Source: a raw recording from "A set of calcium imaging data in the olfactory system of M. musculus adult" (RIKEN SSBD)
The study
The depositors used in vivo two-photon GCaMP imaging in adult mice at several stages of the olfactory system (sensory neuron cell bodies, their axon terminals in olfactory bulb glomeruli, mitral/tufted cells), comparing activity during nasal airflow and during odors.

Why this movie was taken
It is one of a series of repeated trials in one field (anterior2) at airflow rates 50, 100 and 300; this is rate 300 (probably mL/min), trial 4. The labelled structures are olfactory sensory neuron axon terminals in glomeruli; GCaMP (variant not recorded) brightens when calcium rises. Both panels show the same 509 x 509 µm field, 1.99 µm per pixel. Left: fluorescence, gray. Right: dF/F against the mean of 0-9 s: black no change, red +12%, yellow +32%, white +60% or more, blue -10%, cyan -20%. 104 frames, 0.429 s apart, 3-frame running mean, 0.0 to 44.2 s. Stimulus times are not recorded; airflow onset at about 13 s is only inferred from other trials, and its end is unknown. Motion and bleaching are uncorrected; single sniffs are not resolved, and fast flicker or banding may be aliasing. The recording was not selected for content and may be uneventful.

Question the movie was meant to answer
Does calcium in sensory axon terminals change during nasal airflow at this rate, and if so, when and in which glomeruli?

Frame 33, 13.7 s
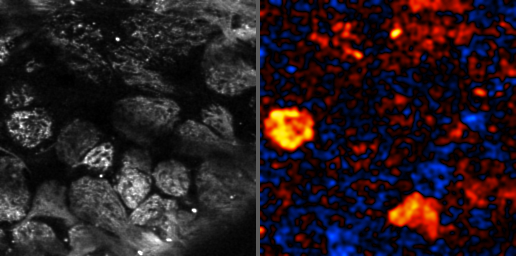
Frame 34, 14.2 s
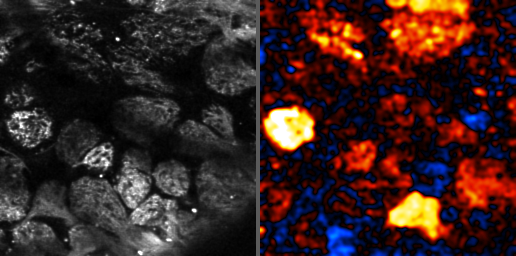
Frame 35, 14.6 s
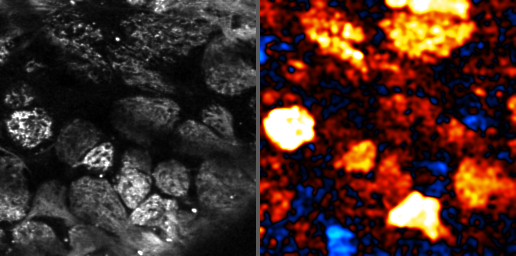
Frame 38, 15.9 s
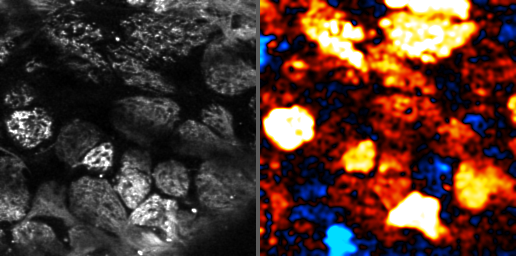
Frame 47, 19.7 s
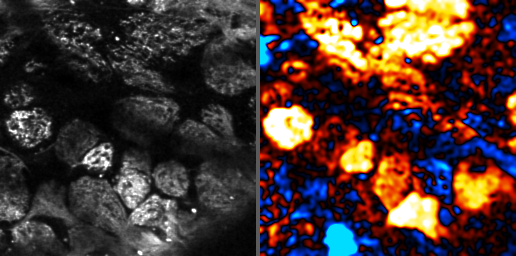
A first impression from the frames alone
One glomerulus loses calcium signal while others gain it, starting at the same moment but developing and lifting more slowly. Seen: a compact, sharply bounded dimming appears at about 13.7 s with the first responders. It deepens past 20% by about 15-16 s, is deepest near 21-25 s, starts to lift about 1 s after the responders fall, and reaches baseline only near 35 s. The notes report it in all repeats at this rate. Established: sensory neurons fire spontaneously and their terminals carry GABA-B and D2 receptors, so resting calcium can be reduced. Inference: a fast start with slow deepening and slow release could mean reduced firing of one receptor type (airflow removing an ambient ligand, or inverse agonism) or accumulating presynaptic inhibition. Most neighbours of the strong responders are not suppressed this deeply, which favours a receptor-specific cause over general lateral inhibition. A repeatable focal shift remains possible.

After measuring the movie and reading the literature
Airflow dims one smell-input glomerulus while others brighten
In one imaged spot of a mouse's smell centre, the nerve endings in one small input unit lost about 20 to 50% of their calcium-indicator brightness, and then recovered it, each time air was apparently blown through the nose (6 of 6 recordings opened), while other units brightened; why is not known.

Not tested first: no structural marker, z-stack, no-airflow trial, somata or receptor block exists here, so neither the cause nor a small focus contribution can be settled.

Most responding terminals in this field brighten from 13.7 s and fall by 24.5-24.9 s, so airflow lasts about 10 s (inferred). The lowest glomerulus does the opposite. In the gray panel it falls to -49% in this trial and is within 5% of baseline by 31.7 s. It dims in 6 of 6 trials opened: -48, -42 and -34% at rate 300, -24% at 100, and -20 and -19% at 50, against at most 2% in pre-stimulus windows. All are one field, probably one mouse.

Two parts of the first reading fail. The dimming trails the first responders by 0.9-2.1 s in 5 of 6 trials; only here is the lag within a frame. And a second glomerulus, cut by the left edge, dims by 10-35% in 6 of 6.

Could the processing make it? The 3-frame mean blurs onset by about a frame but cannot create a ten-second fall; the clipped colours were not used. Movement is real but small in two rate-300 trials. In three trials with stable texture the glomerulus still loses 19-24%, and simulated sideways shifts up to 2 px give 5% or less.

A fall below rest implies tonic activity, which is established for these neurons. I favour reduced firing of this receptor type at the nose (45%) over inhibition of its terminals (35%), but narrowly. For it: excitation drops about tenfold from this trial to rate 50 while dimming drops only 2.4-fold, and adjacent glomeruli are spared when excitation is greatest. Against it: dimming depth tracks in-field excitation across the six trials (r = 0.96), a top-edge glomerulus stays near +50% at low rates, and neighbours dim weakly at rate 100. Flow could drive both, so the correlation does not decide. The overshoot after recovery, up to +13%, is unexplained.

The dataset's paper is probably Iwata et al. 2017 and could not be read; the file name suggests these trials feed its Figure 1D. The nearest paper opened, PMC7335155, reports inhibitory responses to odors in sensory glomeruli; clean-air suppression is reported in tufted cells. What I did not find in open papers is a sustained fall in sensory terminals during airflow without a recorded odor: a new case of a known kind.

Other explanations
1. Presynaptic inhibition accumulating at the terminals (GABA-B/D2): about 35%. For: depth tracks excitation (r 0.96, 6 trials); lag; slow build and release; weak dimming of neighbours at 100; sustained drive remains at the top edge. Against: excitation falls about tenfold from 300_4 to rate 50 while dimming falls only about 2.4-fold; adjacent glomeruli are spared in the trials with most excitation; PMC7335155 says GABA-B reduction is largely intraglomerular, citing McGann 2005, and this glomerulus shows little or no excitation first. Inputs outside the field are unseen.

2. Focus or tissue movement as the main cause: about 10%. For: 0.2-0.4 px movement and texture change in 300_4 and 300_3; at 4 px simulated shifts give up to -10% and correlate up to 0.58 with the real change. Against: stable texture in 100_2, 50_4 and 50_2 with 19-24% loss; in 300_4 the global shift is still about 0.2 px at about 30 s when dimming has nearly lifted.

3. Haemodynamic, pH or flavoprotein change: about 5%. Against: sharp edges and a surround ring at -4% in 300_4.

4. Bleaching, display or averaging artefact: <2%. The signal recovers; the gray panel, not the clipped colours, was measured. Remaining few percent: other.

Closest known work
Nearest opened: PMC7335155: OMP-GCaMP3 terminals and somata; inhibitory responses were more easily detected in glomeruli than in somata. Same: decreases in sensory glomeruli. Differs: evoked by odors, not airflow. It cites Inagaki, Iwata, Iwamoto & Imai 2020 (widespread OSN inhibition in vivo; not opened, known by title) and Xu 2020 (PMC7443284, not in the collection).

PMC13116878 (opened): stable glomerulus-specific basal calcium, reduced by nasal TTX and nostril plugging; some glomeruli slightly rose or fell with changed air. Same: a tonic level that can fall. Differs: awake mice, Twitch-2B in mixed cell types, slow maps; there less airflow lowers activity, here apparent onset of flow lowers it.

PMC6597857 (opened): 21 of 231 superficial tufted cells suppressed by clean-air inhalation. Same: suppression by air alone. Differs: output neurons, phasic.

PMC3578271 (opened): an odor-evoked glomerular OGB-1 decrease and odor-inhibited, tonically active juxtaglomerular cells. Differs: odor; mixed or postsynaptic label.

PMC11908152 (opened): odor-suppressed mitral/tufted glomeruli; postsynaptic.

Left as new, in open papers searched: a sustained fall of sensory-terminal signal during airflow without a recorded odor.

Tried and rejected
- My earlier claim that in-field excitation is gone at rates 50 and 100 is withdrawn: a net field mean near zero hid one glomerulus at about +0.5.
- Independence of dimming from excitation: not supported (r = 0.96 over 6 trials); only strict proportionality fails.
- Bright beads as focus markers: the brightest were saturated and others lay in or next to the ROI, where two puncta dimmed in most trials; texture correlation of neighbours was used instead.
- In-plane shift as cause: fails on amplitude.
- 'Simultaneous onset': rejected in 5 of 6. 'Only one glomerulus': rejected.
- Dose-response by rate: ordered 300 > 100 > 50, but n = 3, 1, 2; not a test.
- Small dim patches elsewhere: unreliable because of movement and edges.

